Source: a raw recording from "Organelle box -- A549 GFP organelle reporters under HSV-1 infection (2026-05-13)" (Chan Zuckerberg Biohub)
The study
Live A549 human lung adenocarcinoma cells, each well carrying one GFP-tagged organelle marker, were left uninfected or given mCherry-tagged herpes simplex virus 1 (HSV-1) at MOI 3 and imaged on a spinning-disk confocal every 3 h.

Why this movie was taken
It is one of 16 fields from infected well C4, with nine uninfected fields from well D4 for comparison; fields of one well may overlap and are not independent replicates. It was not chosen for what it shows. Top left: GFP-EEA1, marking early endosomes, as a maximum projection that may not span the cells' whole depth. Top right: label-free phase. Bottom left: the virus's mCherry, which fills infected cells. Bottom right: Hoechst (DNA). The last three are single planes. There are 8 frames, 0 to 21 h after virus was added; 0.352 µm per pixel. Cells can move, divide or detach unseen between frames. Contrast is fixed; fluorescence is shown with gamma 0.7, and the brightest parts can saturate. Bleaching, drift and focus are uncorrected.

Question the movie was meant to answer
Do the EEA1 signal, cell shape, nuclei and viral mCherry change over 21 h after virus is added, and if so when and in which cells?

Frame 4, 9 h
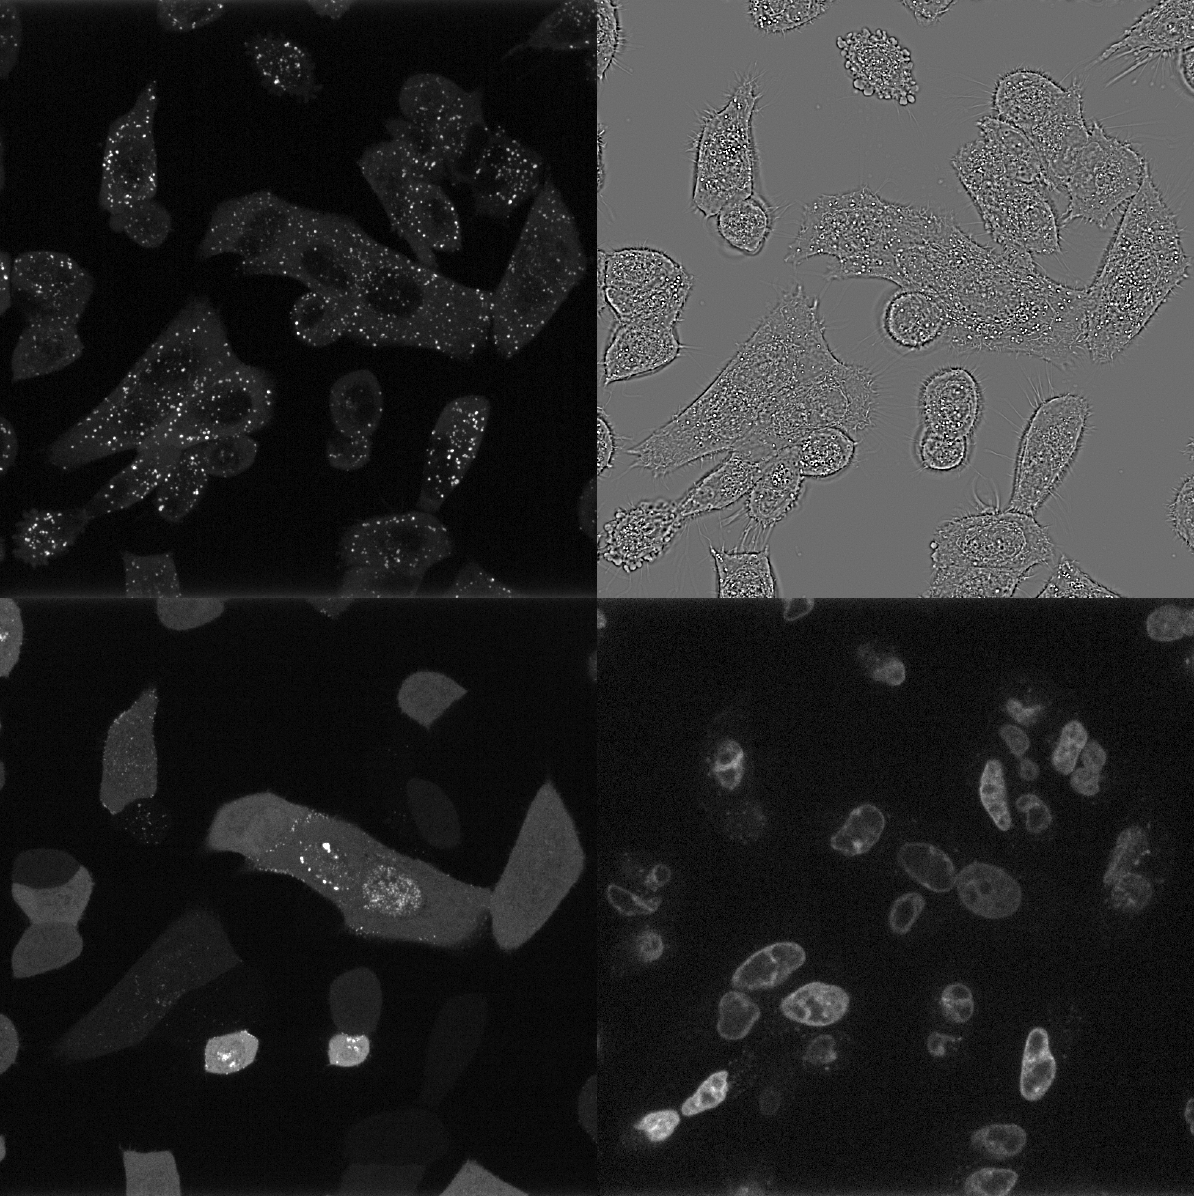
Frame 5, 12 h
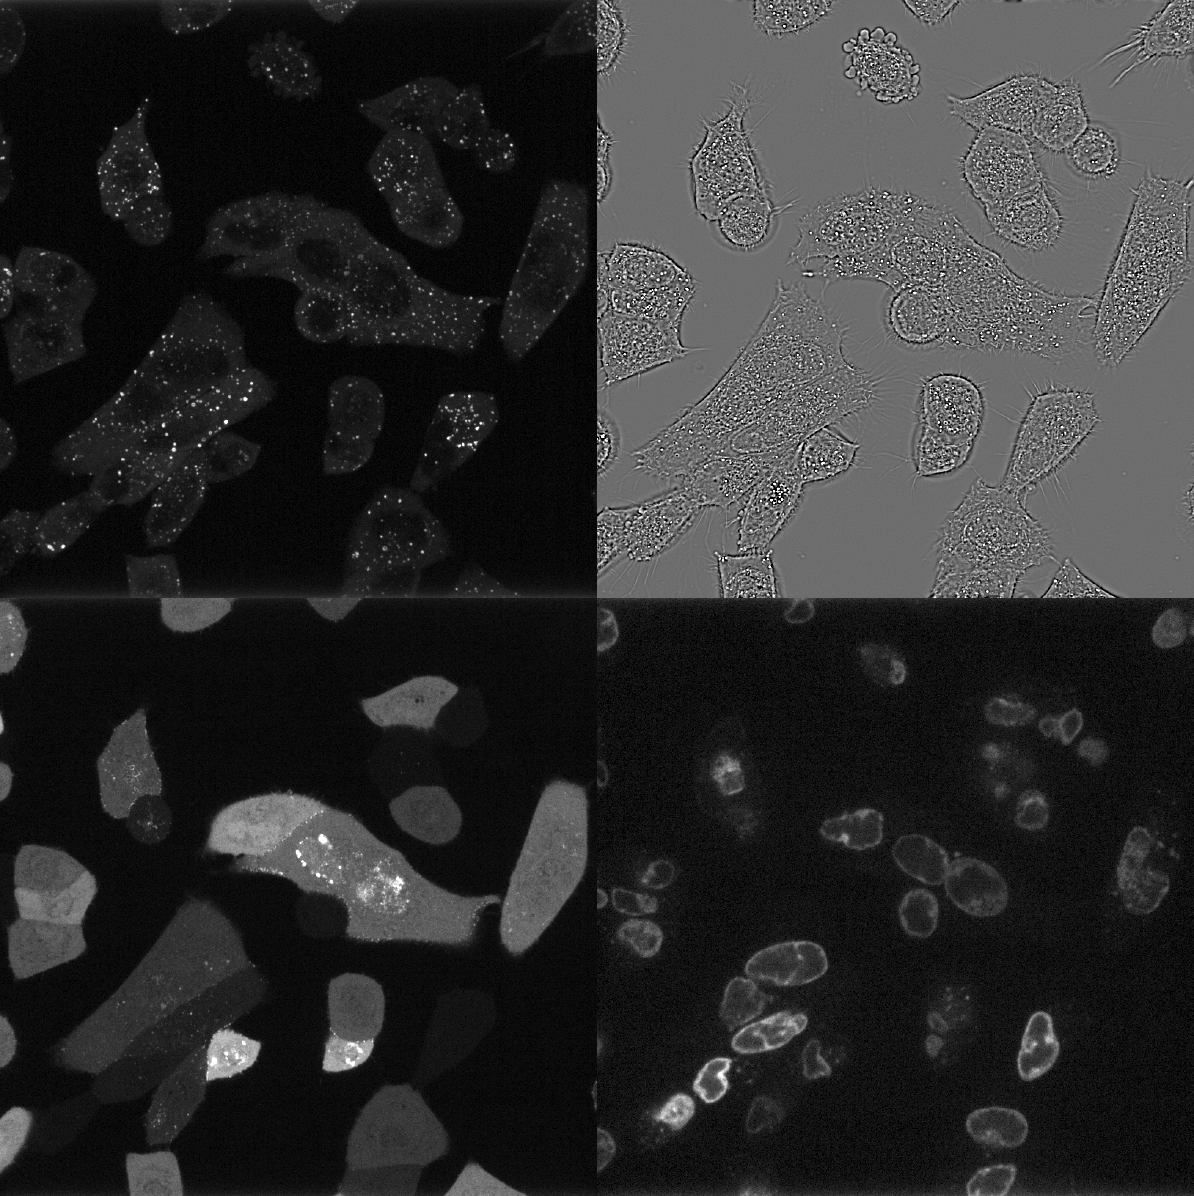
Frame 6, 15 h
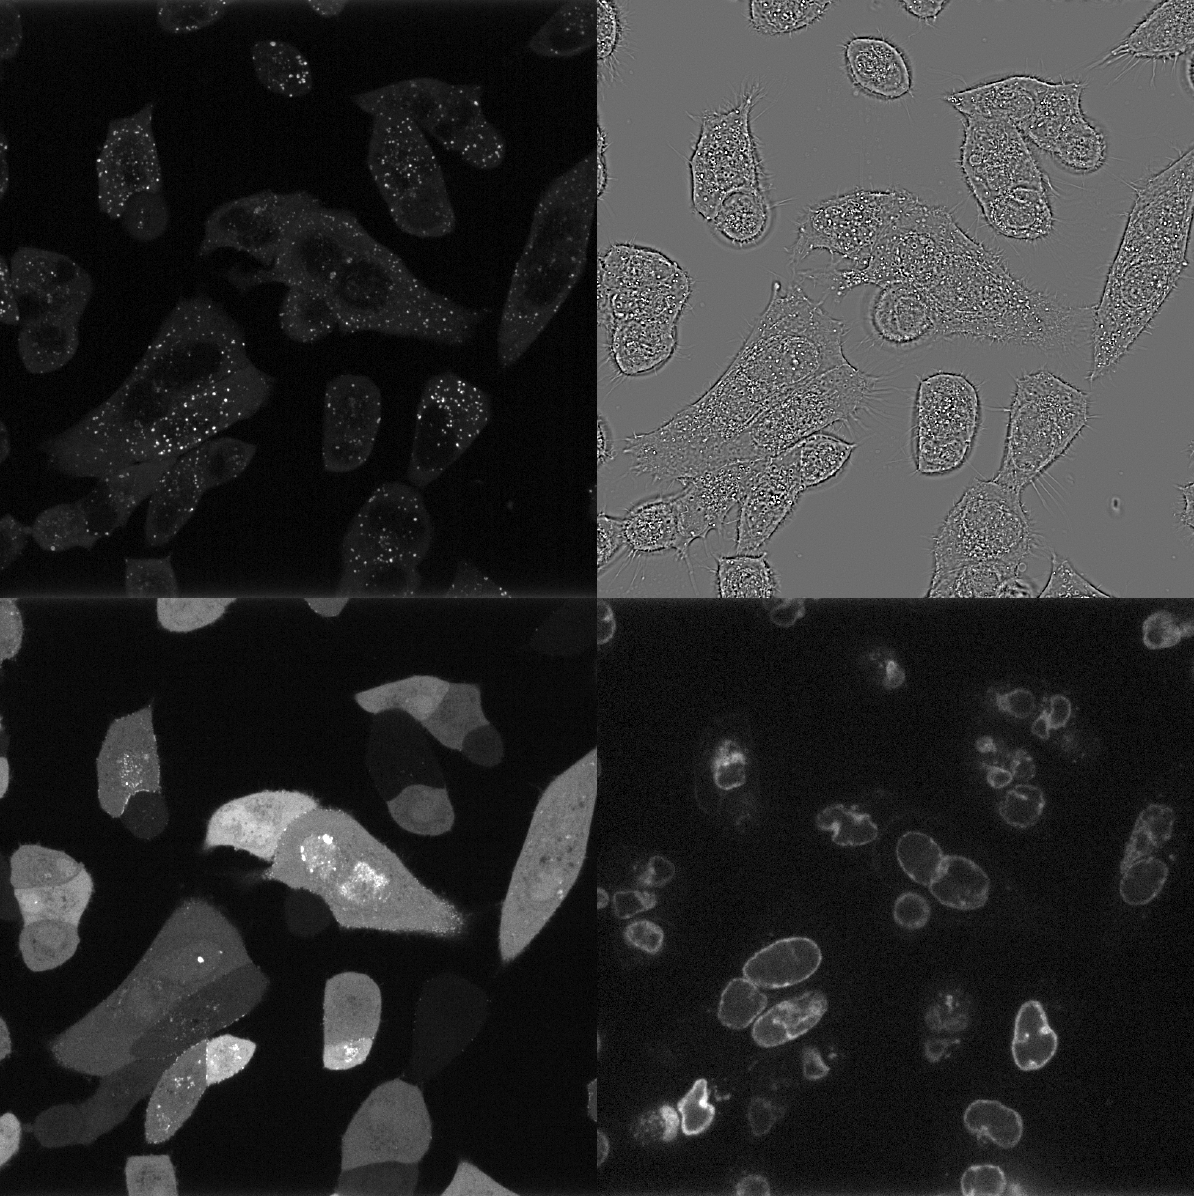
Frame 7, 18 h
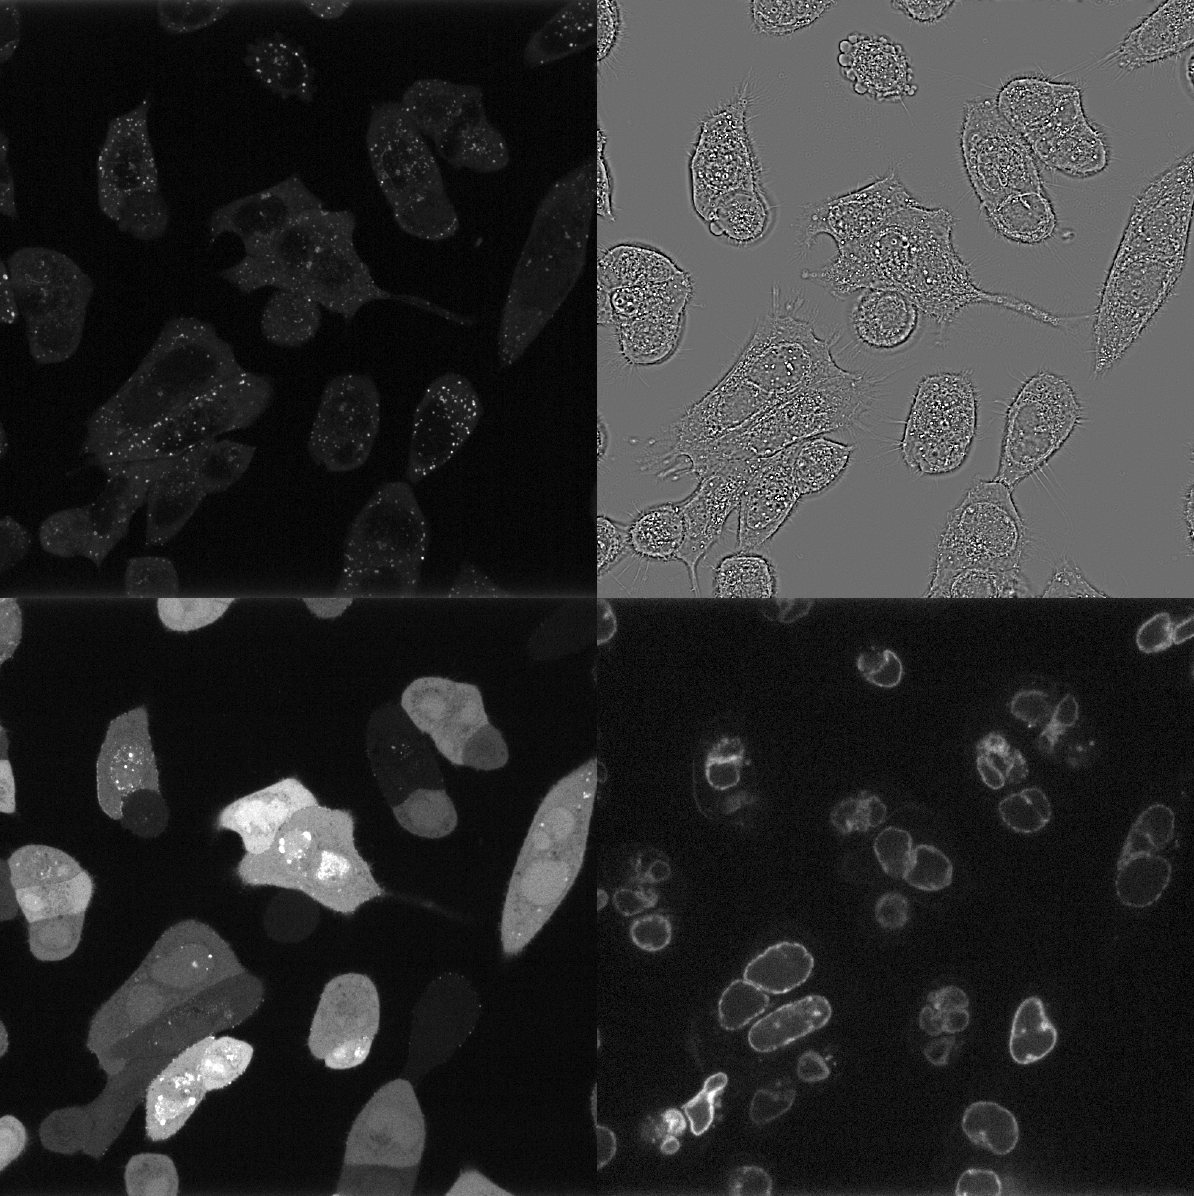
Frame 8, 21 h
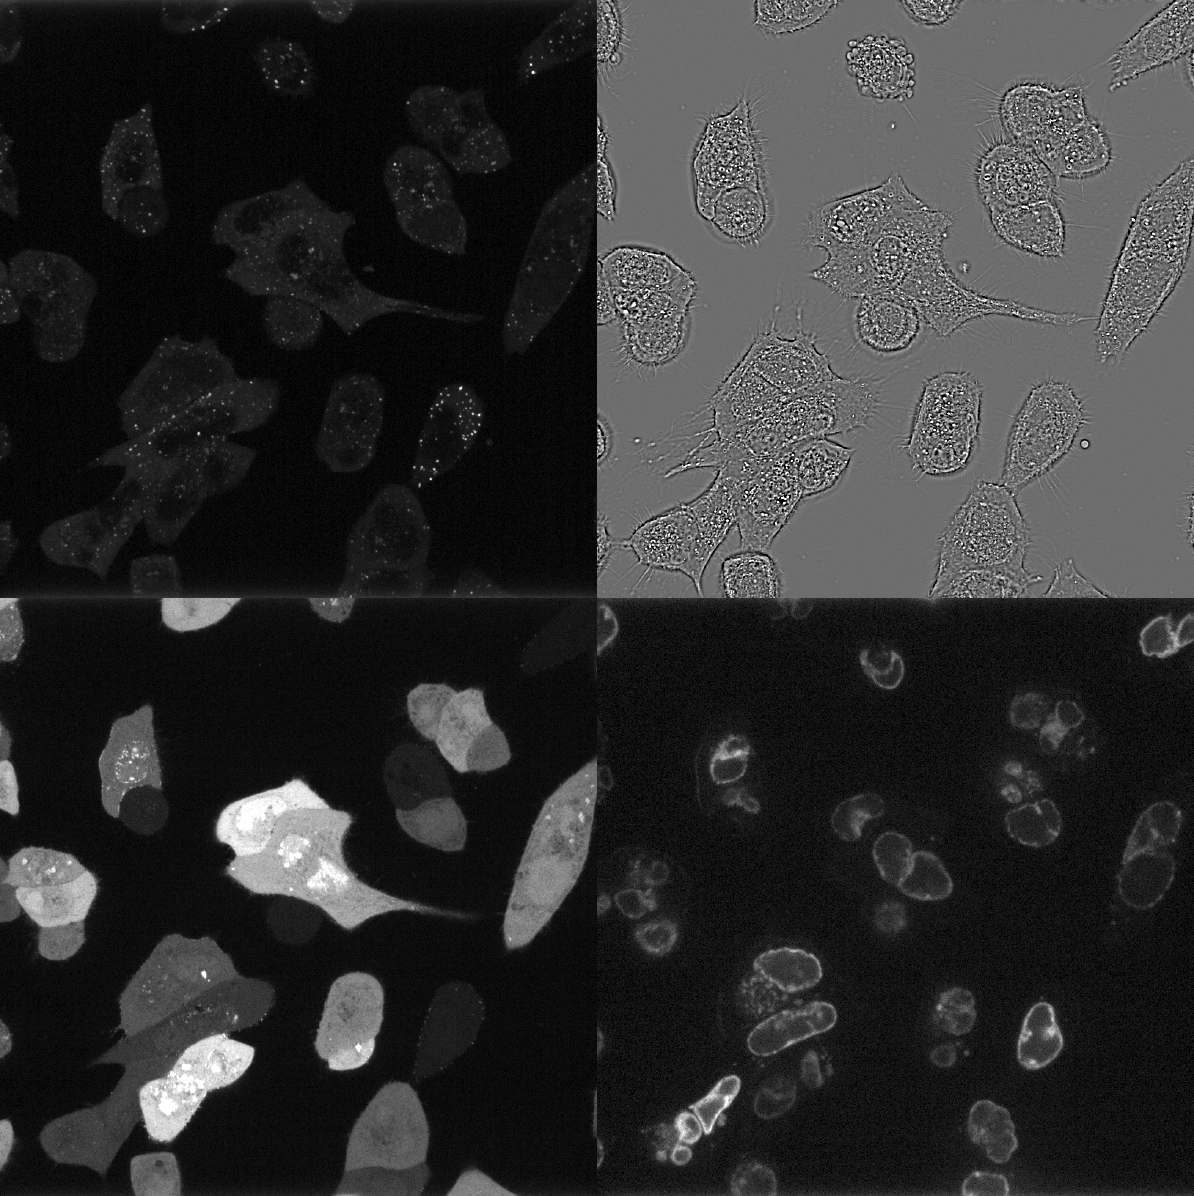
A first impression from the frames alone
Low-reporter cells stay low for many hours beside bright neighbours, so variation is not only a delayed start. Seen: several cells become faintly positive around 9-12 h and remain faint to 21 h, while other late cells rise steeply, such as the dimmer member of the small lower-left pair and the lower cell of the upper-right group. Inference: there may be two kinds of variation, late starters that catch up and cells that plateau at low output. The plateau cells could be in abortive or restricted infection, translational shutoff, an interferon-primed state or a state of low genome number. The earlier account of unequal clocks covers only the first kind.

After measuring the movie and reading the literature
Some infected cells stay dim, not just late
In one well of herpes-infected lung cells, four named cells switched on the virus's red marker by about 9 to 12 hours yet stayed roughly five to ten times dimmer than a typical cell at 21 hours, so cells differ in how much marker they make as well as when they start; whether the dim cells are a separate kind is undecided.

Two tests the mechanism needs cannot be run: staining for viral early and late proteins, and total mCherry from a stack. The test for two classes was run and does not decide. The claim kept is narrower: start time alone does not explain reporter level.

The observation holds for 4 of 4 named cells. They end at 26-48 units at 21 h, against a median near 250. The pear-shaped cell is detectable by 9 h and climbs only from 14 to 33. Uninfected wells stay at 8-10. Two neighbours at 16 and 55 at 12 h reach 382 and 735.

The cleanest test compares cells at the same level at the same time. Ten cells at 10-25 units at 12 h end anywhere from 26 to 381. Simulated pure delay does not reproduce this spread even with 50% cell noise. Fits agree: start plus amplitude beats start alone or amplitude alone in 68 cells, in 4 of 4 fields separately, and in the 64 cells left after removing the named ones. Delay still matters, since later onset goes with lower final level (rho -0.56).

Whether there are two kinds of cell is unsettled. Two mixture tests prefer one population and one marginally prefers two. Most dim cells are still rising: 15 cells at 5-60 units at 15 h rose a median 2.0-fold by 21 h, while the brightest 13 rose 1.2-fold. That speaks against a general plateau class. Cells below 60 at 21 h are 9 of 76, in two of four fields; only two early starters, both in the main field, are that dim. All fields are one well.

The cause is untested. The pear cell shows rim-like Hoechst at 15 and 21 h; the round cell below the central one does so at 15 h only. This resembles published chromatin margination (abstract) and makes early abortion less likely for them, but dim nuclei as a group do not differ significantly from control (n=5, p=0.2). Brighter EEA1 puncta in dim cells is weak and absent in one field at 21 h.

Could processing produce it? mCherry is a single plane, not a projection; gamma was inverted, and saturation affects only bright cells. Focus may add mild spread, but tall round dim cells touching bright ones make it an unlikely main cause.

The finding is already in print in general form: PMC5676043 separated lag, slope and total reporter, with about 10% of cells slowing or stopping. What remains is a confirmation in A549 cells to 21 h.

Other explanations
1. Pure delay with one common curve. For: rho -0.56 onset vs final. Against: matched-level spread beyond the simulated null, worse fit in 4 of 4 fields. 0.03.
2. Two discrete states. For: capped-background mixture marginally prefers two (204.4 vs 205.7). Against: the other two mixtures prefer one, intermediates exist, most dim cells still rise. Small hand-chosen sample. 0.2.
3. Focus or thickness (mCherry is one plane). For: true total mCherry cannot be measured. Against: two low cells are round and tall in phase and touch much brighter cells; in-plane area of low cells is similar to bright ones. Main cause 0.05; part of the mild spread, likely.
4. Haze from bright neighbours. Against: sharp edges, uniform fill, background 8-13. 0.02.
5. Division after onset stops the reporter, as published. No division of a named low cell noticed in 3 h frames; unseen ones not excluded. 0.1.
6. Few genomes, translational shutoff, interferon priming, restriction or abortion: none measured; not separable here.
7. Some steep risers gain mCherry by fusion with a bright neighbour (two touching pairs converge). Open for those pairs; comparable steps occur elsewhere, up to x8.7 per 3 h. Does not affect the low cells.

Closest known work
PMC5676043 (Drayman 2017, opened) is the nearest. CFP-expressing HSV-1, single-cell time-lapse: lag, slope and total reporter measured separately (CV 0.34, 0.74, 0.88); in about 10% of cells expression slows or stops, largely explained by division after onset. Same: start time and output both vary; some cells level off. Differs: 12 h, 20 min frames, another reporter, many more cells. Left as new here: only A549 cells to 21 h, and the nuclear state of two dim cells.
PMC6570482 (opened): ICP4-YFP in fibroblasts, variable timing, rate and level; antiviral response in rare abortive cells. Differs: mostly 5 h.
PMC10901367 (opened): neurons and Vero cells in drops; earlier onset with dose, 'stalled' neurons lacking the late reporter. Differs: stall defined by a second reporter.
PMC5671993 (opened): mCherry HSV-1 single-cell curves, onset spread over 3 h. Start-time half.
PMC12153267 (opened): late-protein reporter level varies; progeny above a threshold. Endpoint sorting.
PMC7948757 (opened): infection stages differ widely at one time.
PMC6832731 (not opened, abstract): gradual chromatin margination in HSV-1 infection.

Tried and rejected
Minimum-filter background was too high inside large cells; capped at 13 for fits. ROIs crossing into neighbours were corrected or dropped. A first null simulation crashed and was rerun. Shift-only held-out 15 h error (1.09) reflects an unstable fit and is not relied on. Field-overlap patch matching scored high everywhere because smooth cell patches match anywhere; not used. Area masks in a check failed or merged objects at some frames (pear at 12 h; zero area for two cells at one frame each). Nuclear segmentation caught few dim cells; the lobed upper-right nuclei were not reliably measured. Cells were chosen by hand, favouring clear, non-punctate ones, so counts are not population rates.

